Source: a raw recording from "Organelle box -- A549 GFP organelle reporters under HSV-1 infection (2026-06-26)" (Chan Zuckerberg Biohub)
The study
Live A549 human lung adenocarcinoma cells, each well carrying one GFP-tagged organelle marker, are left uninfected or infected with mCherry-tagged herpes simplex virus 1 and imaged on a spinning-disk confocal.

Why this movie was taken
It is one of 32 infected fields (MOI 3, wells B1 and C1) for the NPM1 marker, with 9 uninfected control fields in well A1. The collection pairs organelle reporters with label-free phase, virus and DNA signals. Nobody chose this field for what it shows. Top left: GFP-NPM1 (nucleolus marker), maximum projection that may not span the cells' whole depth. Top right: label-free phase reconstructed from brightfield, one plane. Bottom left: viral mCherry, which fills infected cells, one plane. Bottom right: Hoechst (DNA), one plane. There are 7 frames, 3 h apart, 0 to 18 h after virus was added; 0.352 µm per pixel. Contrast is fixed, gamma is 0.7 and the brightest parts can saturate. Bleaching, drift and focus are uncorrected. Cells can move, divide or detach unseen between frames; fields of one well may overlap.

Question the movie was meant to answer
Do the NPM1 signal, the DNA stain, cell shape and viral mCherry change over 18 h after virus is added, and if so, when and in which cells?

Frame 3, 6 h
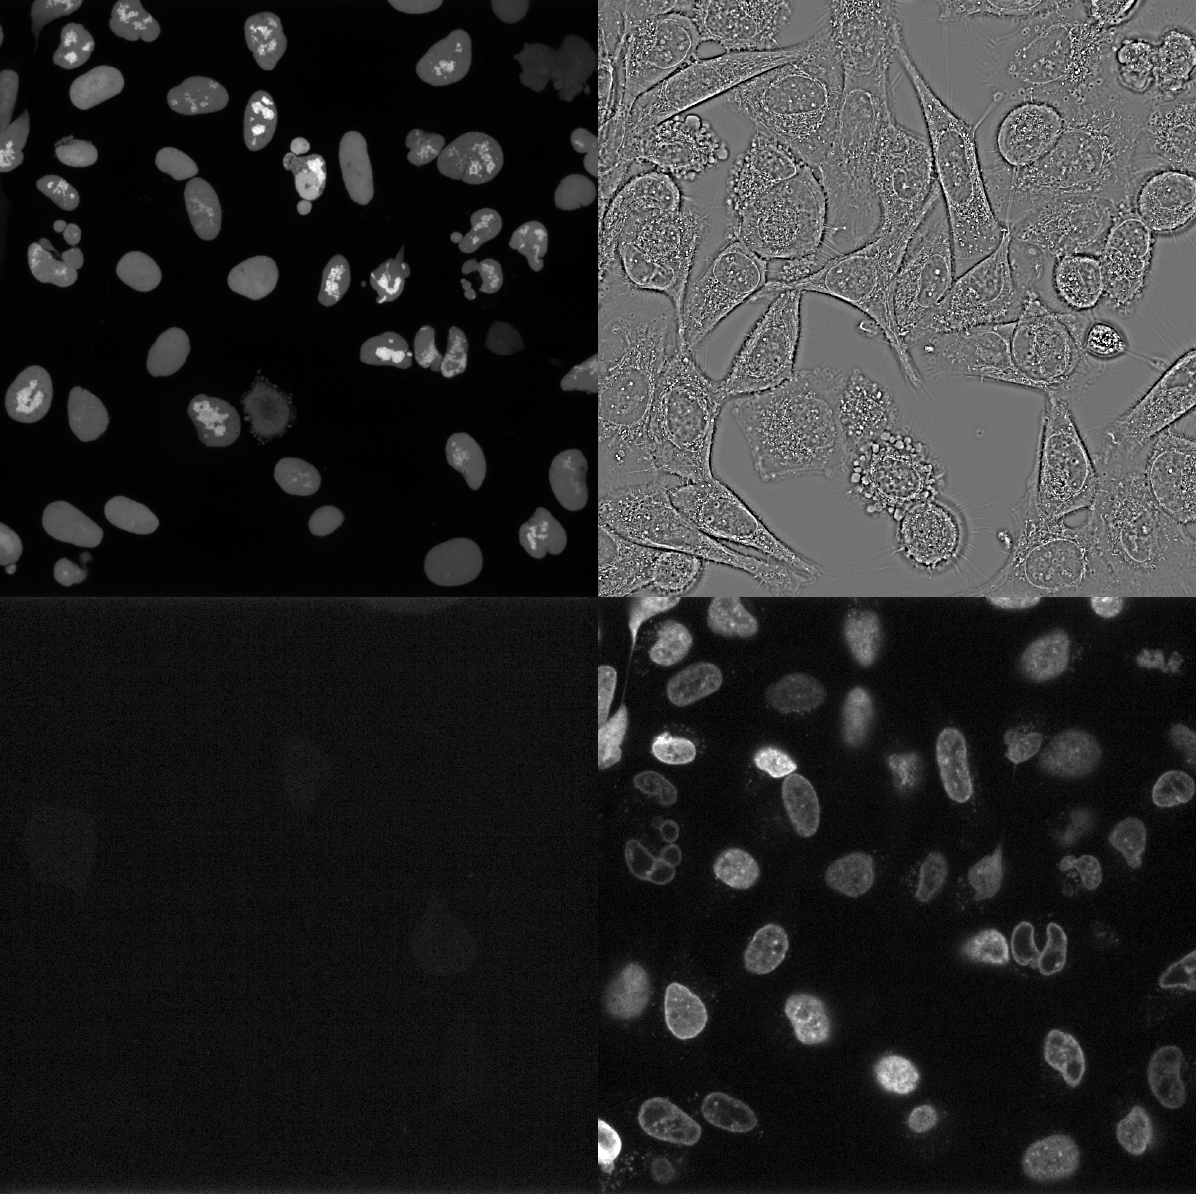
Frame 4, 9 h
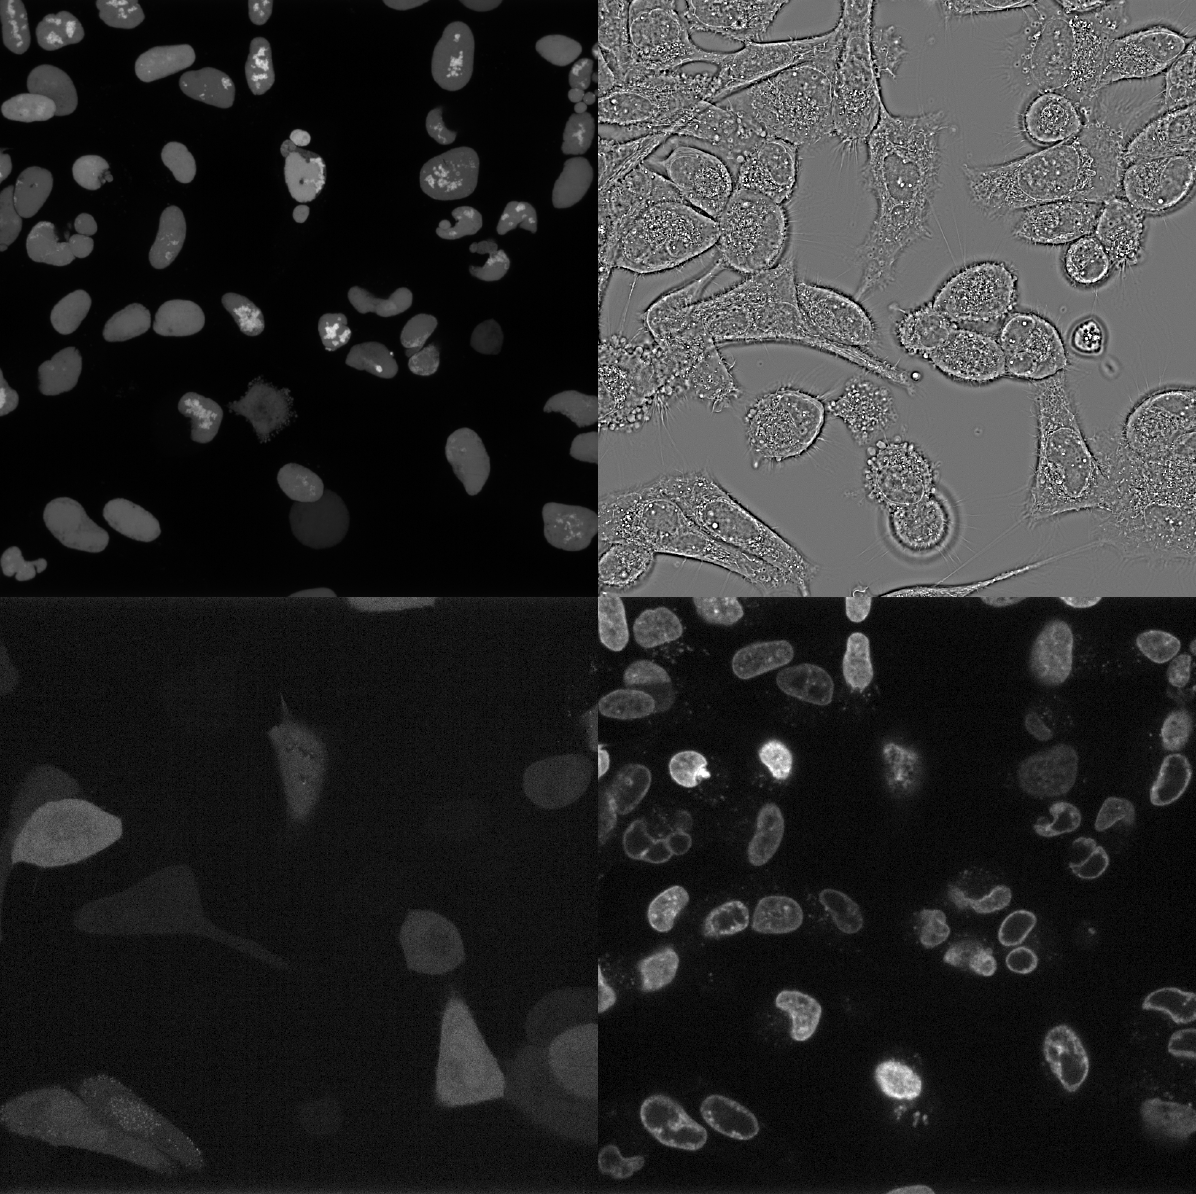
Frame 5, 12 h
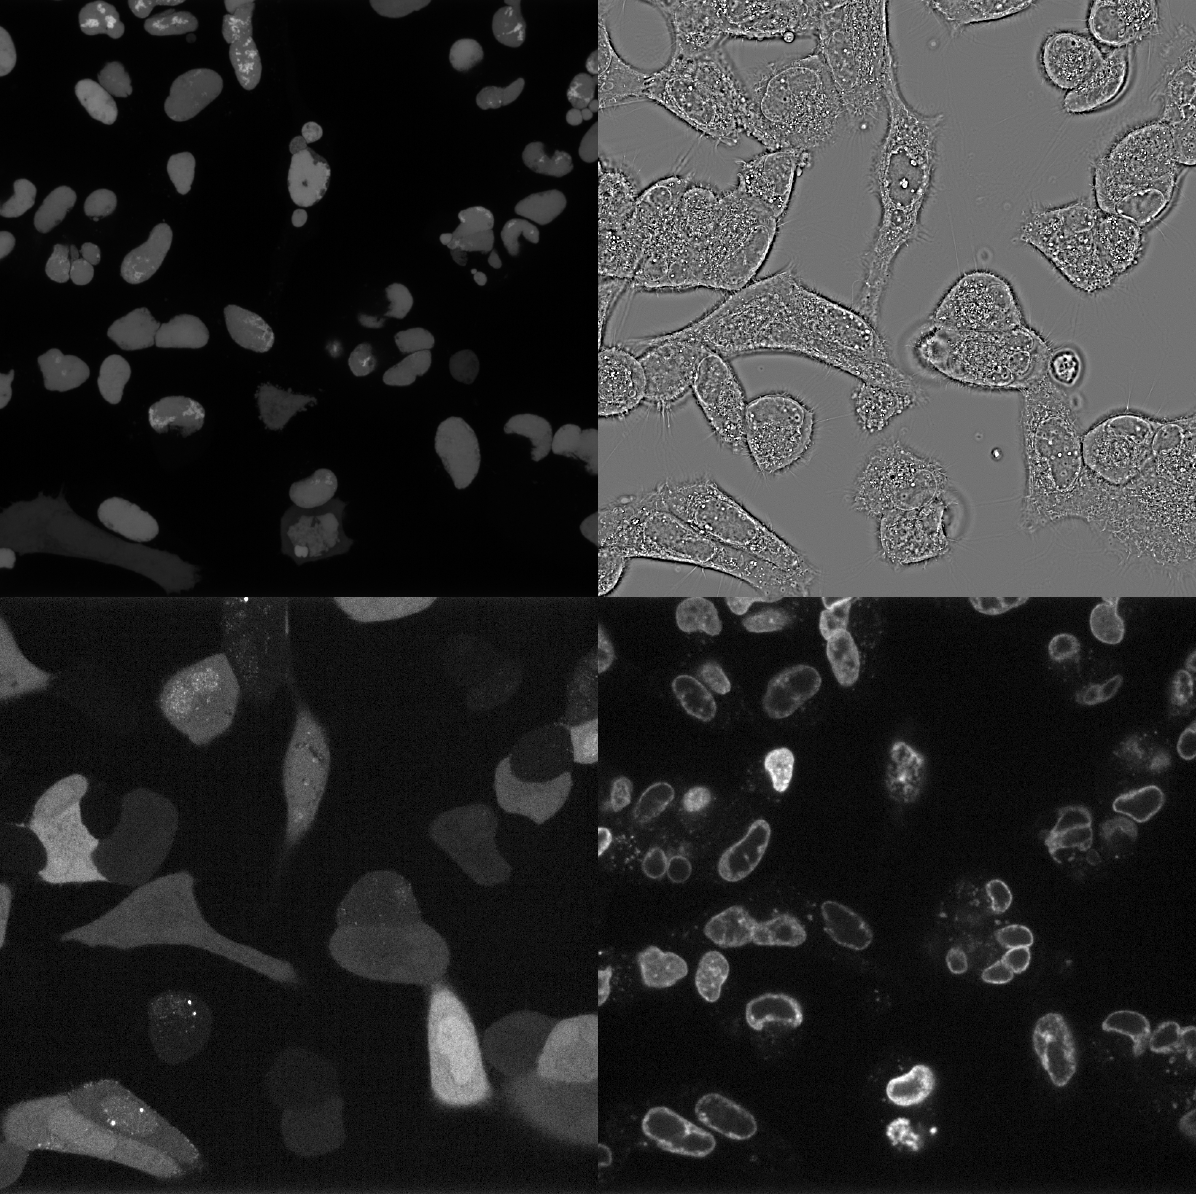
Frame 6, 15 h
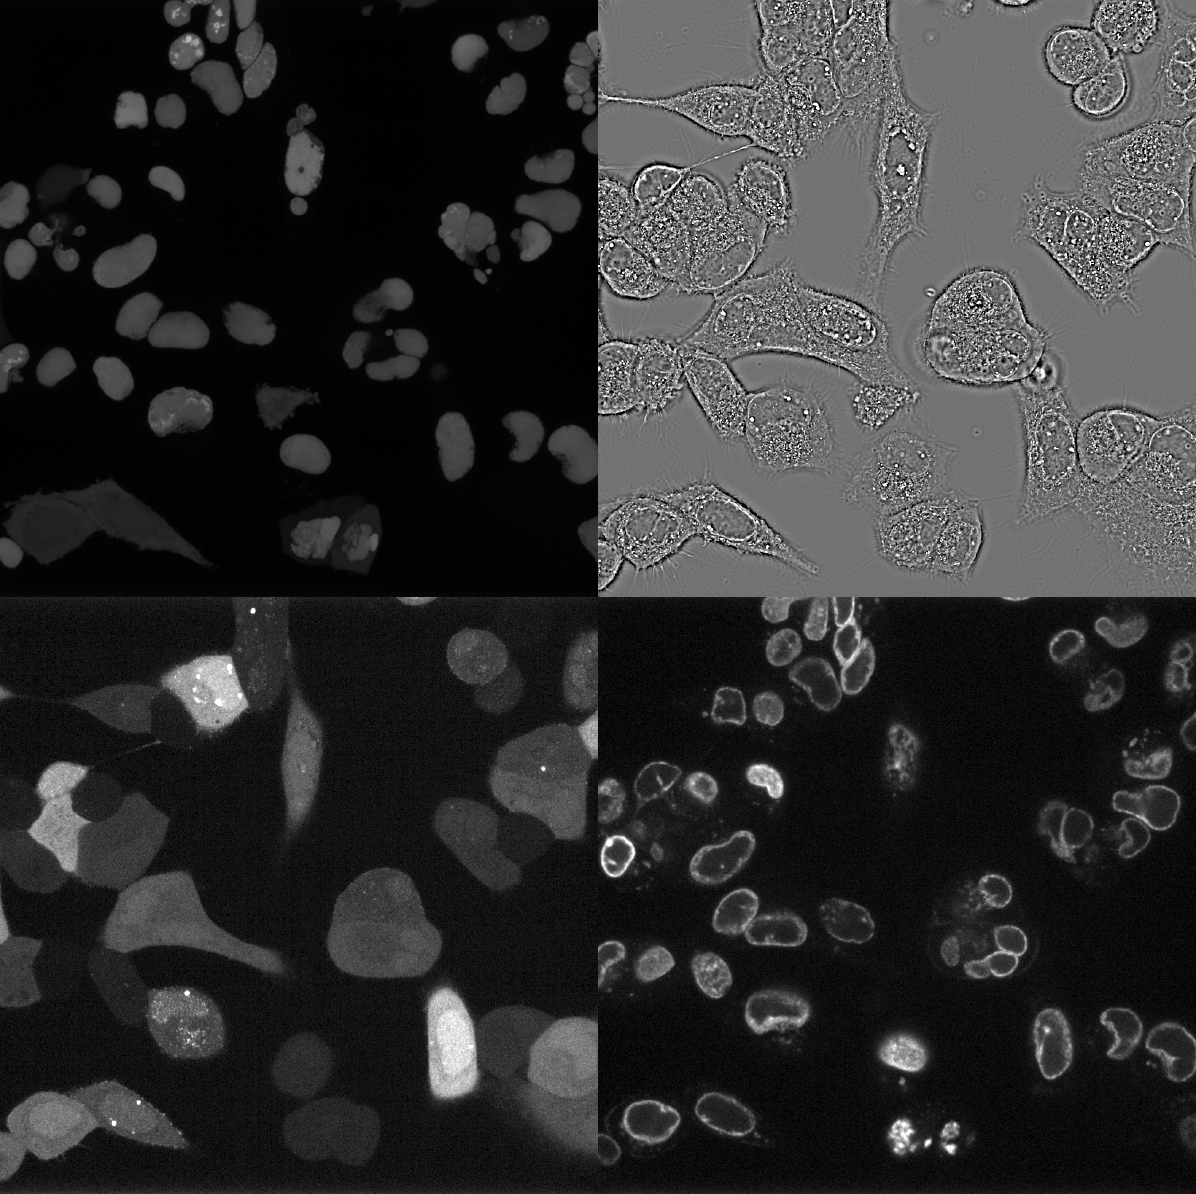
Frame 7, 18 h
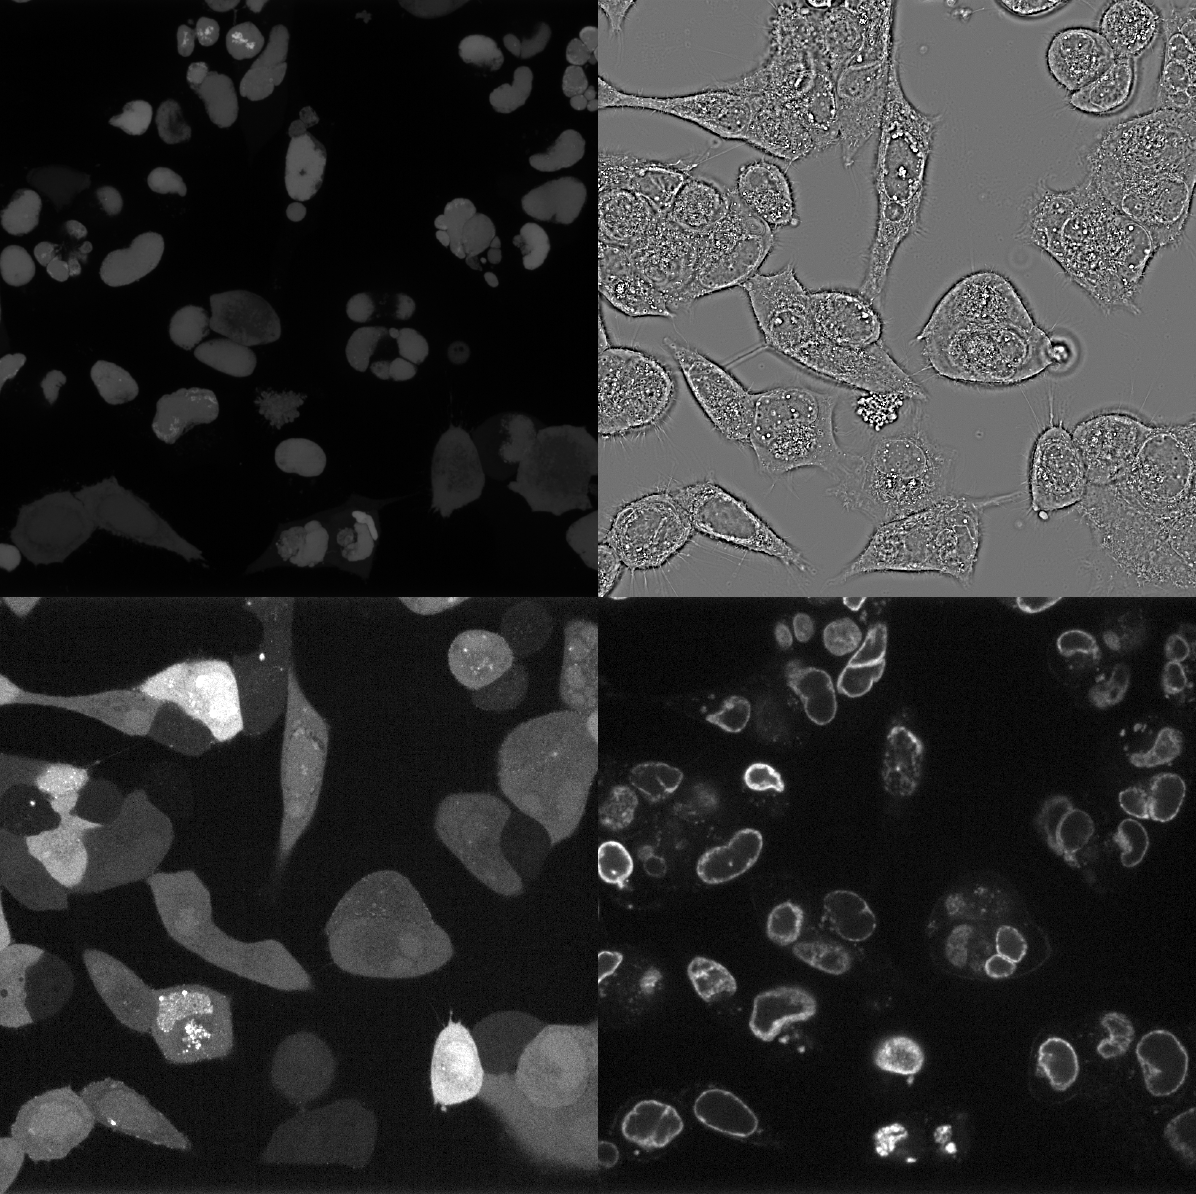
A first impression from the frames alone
GFP-NPM1 fills the cytoplasm while chromatin rims persist, and its timing does not follow viral mCherry level. Seen: after NPM1 leaves nucleoli, some cells take a second step in which NPM1 spreads through the whole cell body (first at 12 h, more by 15 and 18 h). Their Hoechst rims stay closed and smooth, so the nuclei have not disintegrated. The brightest upper-left cell keeps NPM1 nuclear at 18 h while dimmer cells have lost it. Known: HSV-1 disperses nucleolar NPM1 and alters the lamina and nuclear pores. Inference: a separate late failure of nuclear retention, through a leaky envelope, altered pores or NPM1 modification, set by something other than reporter expression. Mitosis also releases NPM1, but the persisting rims argue against it here.

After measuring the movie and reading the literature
Nuclear protein suddenly floods some herpes-infected cells
In 17 of 98 clearly infected nuclei scored at 18 h, the nucleolar protein NPM1 had spread through the whole cell while the outline of the DNA usually still looked closed, and this happened mainly where the viral reporter was already strong at 9-12 h, rather than independently of it as first proposed.

The first reader's key idea fails first: NPM1 escape is not independent of viral mCherry. The exception offered, the bright upper-left cell, had no visible mCherry at 9 h and rises late and fast. Over four infected fields, mCherry at 18 h separates 17 escaped from 81 retained nuclei poorly (AUC 0.67), but mCherry at 12 h does so well (0.89, 62 linked nuclei) and at 9 h similarly (0.84, 45 linked). With 22 px linking, 0 of 35 nuclei below 150 units at 12 h escaped, against 11 of 28 above; with the loosest linking, 2 of 46 against 13 of 37. End brightness confuses amount with age.

The escape itself is real. All five named cells show it by eye. In the three with valid ratios, cytoplasm/nucleus GFP rises from 0.009-0.039 to 1.04-1.28 in one 3 h step. Over four fields I classed 22 escaped nuclei; 19 of 19 linked ones lose at least 2.1-fold nuclear GFP in one step, against a median 11% in retained nuclei from 15 to 18 h. Closed rims were scored in 15 of 16, but retained nuclei score the same, and one Hoechst plane shows chromatin, not membrane.

It repeats in 3 of 3 other infected movies, in both wells. In two controls (464 nuclei measurements) 20 were flagged. Those clearly at C/N near 1 by eye had condensed chromosomes; other flags were mostly neighbour overlap or focus. But some control cells show partial filling, for example C/N 0.33 with uncondensed DNA at 0 h, so partial cytoplasmic GFP alone is not specific to infection. The best mitotic cells sit at 45-61 units, near most escaped nuclei; dilution of a conserved pool is an inference, not a measured total.

Other results against a simple clock: 17 of 28 high-mCherry nuclei still retain NPM1 at 18 h, one escaped nucleus shows no mCherry, interpolated onset was weak and reversed in one field, and larger nuclei escape more. Fields of a well may overlap and scoring was not blinded. A maximum projection cannot put GFP into empty cytoplasm but can blur the exact ratio.

Mechanism is untested. Impaired pores are described by electron microscopy (PMC6584977); another paper cites unperturbed gating, and that study could not be opened. A leak, an import block and NPM1 modification all remain. No source paper exists. What is left as new, within the open papers searched, is live single-cell timing of NPM1 leaving the nucleus. An inert NLS reporter with lamin and pore markers at minutes resolution would decide.

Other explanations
1. Mitotic release. For: uninfected mitotic cells reach C/N near 1. Against: escaped nuclei have a peripheral rim and dark interior, and the lower-left pair keeps it over two to three frames. About 0.05 for rim-positive cells; the cell near (305,537) with condensed clumps is another state and was excluded.
2. Import block, active export or NPM1 modification with an intact barrier. For: NPM1 shuttles (established); only one reporter. mCherry is already in both compartments so does not test a leak. Near-equal levels fit a leak but do not exclude this. About 0.4.
3. Dying cells. For: the bright and left-cluster cells shrink, others round. Against: GFP and mCherry stay in the cell, lower-left pair stays spread. About 0.15; no death marker exists.
4. Projection, focus, bleaching or display. Under 0.03 for the cytoplasmic filling: C/N rises 28- to 116-fold in the three measured cells while neighbours stay nuclear. A maximum projection adds cytoplasm lying above the nucleus, so exact C/N and the depth of nuclear loss are uncertain.
5. Independence from infection progress (first reader). For: 17 of 28 high-mCherry nuclei at 12 h retain; one mCherry-negative nucleus at (251,317) escapes, though its cell could lie outside the single mCherry plane. Against: AUC 0.84-0.89 from 9-12 h mCherry. About 0.15.

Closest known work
Nearest opened: PMC6584977 (passages): HSV-1 by EM and super-resolution; dilated or impaired pores, nuclear material protruding into cytoplasm, fewer with Us3 deletion. Same: late impairment of the nuclear barrier. Differs: no NPM1 and no live single-cell timing in the passages read. Left as new: whole-cell NPM1 filling within 3 h in single live cells, and its association with early mCherry.
Contrary: PMC10718459 (passages): says pore gating appears unperturbed in HSV-infected cells, citing Hofemeister & O'Hare 2008, and reports no nuclear antibody access after saponin at 18 h in the infected cells examined.
PMC2519620 (Hofemeister & O'Hare 2008): tried, not available; the most direct prior test, unread.
PMC3019417 (in full): UL24 redistributes B23/NPM1; nucleolin goes throughout the nucleus. First step only.
PMC10535440 (passages): nucleolin dispersed through nucleoplasm at 18 h.
PMC9412354 (passages): KSHV reactivation gives diffuse nuclear or marginal nucleolar NPM1; cites adenovirus protein V moving B23 to cytoplasm.
PMC5378911 (passages): chromatin margination with channels, which fits the rims.
Lymberopoulos 2011 on B23 dispersal was seen only as a citation, so a cytoplasmic B23 result there cannot be excluded.

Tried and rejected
Automated ring ratios alone overcounted (Hoechst one plane, GFP projection); crops were reviewed and 18 h nuclei hand-classed, unblinded. Interpolated mCherry onset was weak because linking often breaks and sets a false late onset; mCherry at 9 and 12 h in linked cells was used instead, and only linked nuclei enter it. A dim cell in field_C_1_6 near (185,190) was first classed as escaped; its history is a blebbing, rounded body without mCherry, so it is in neither the 17 nor the 22. A uniformly GFP-filled star-shaped body near (270,400) in the main movie is present early and is not counted. The scoring script failed once and was rerun. Not run: blinded scoring, whole-cell GFP totals, the other infected fields. Not possible here: membrane, lamin, pore, death or inert NLS markers.

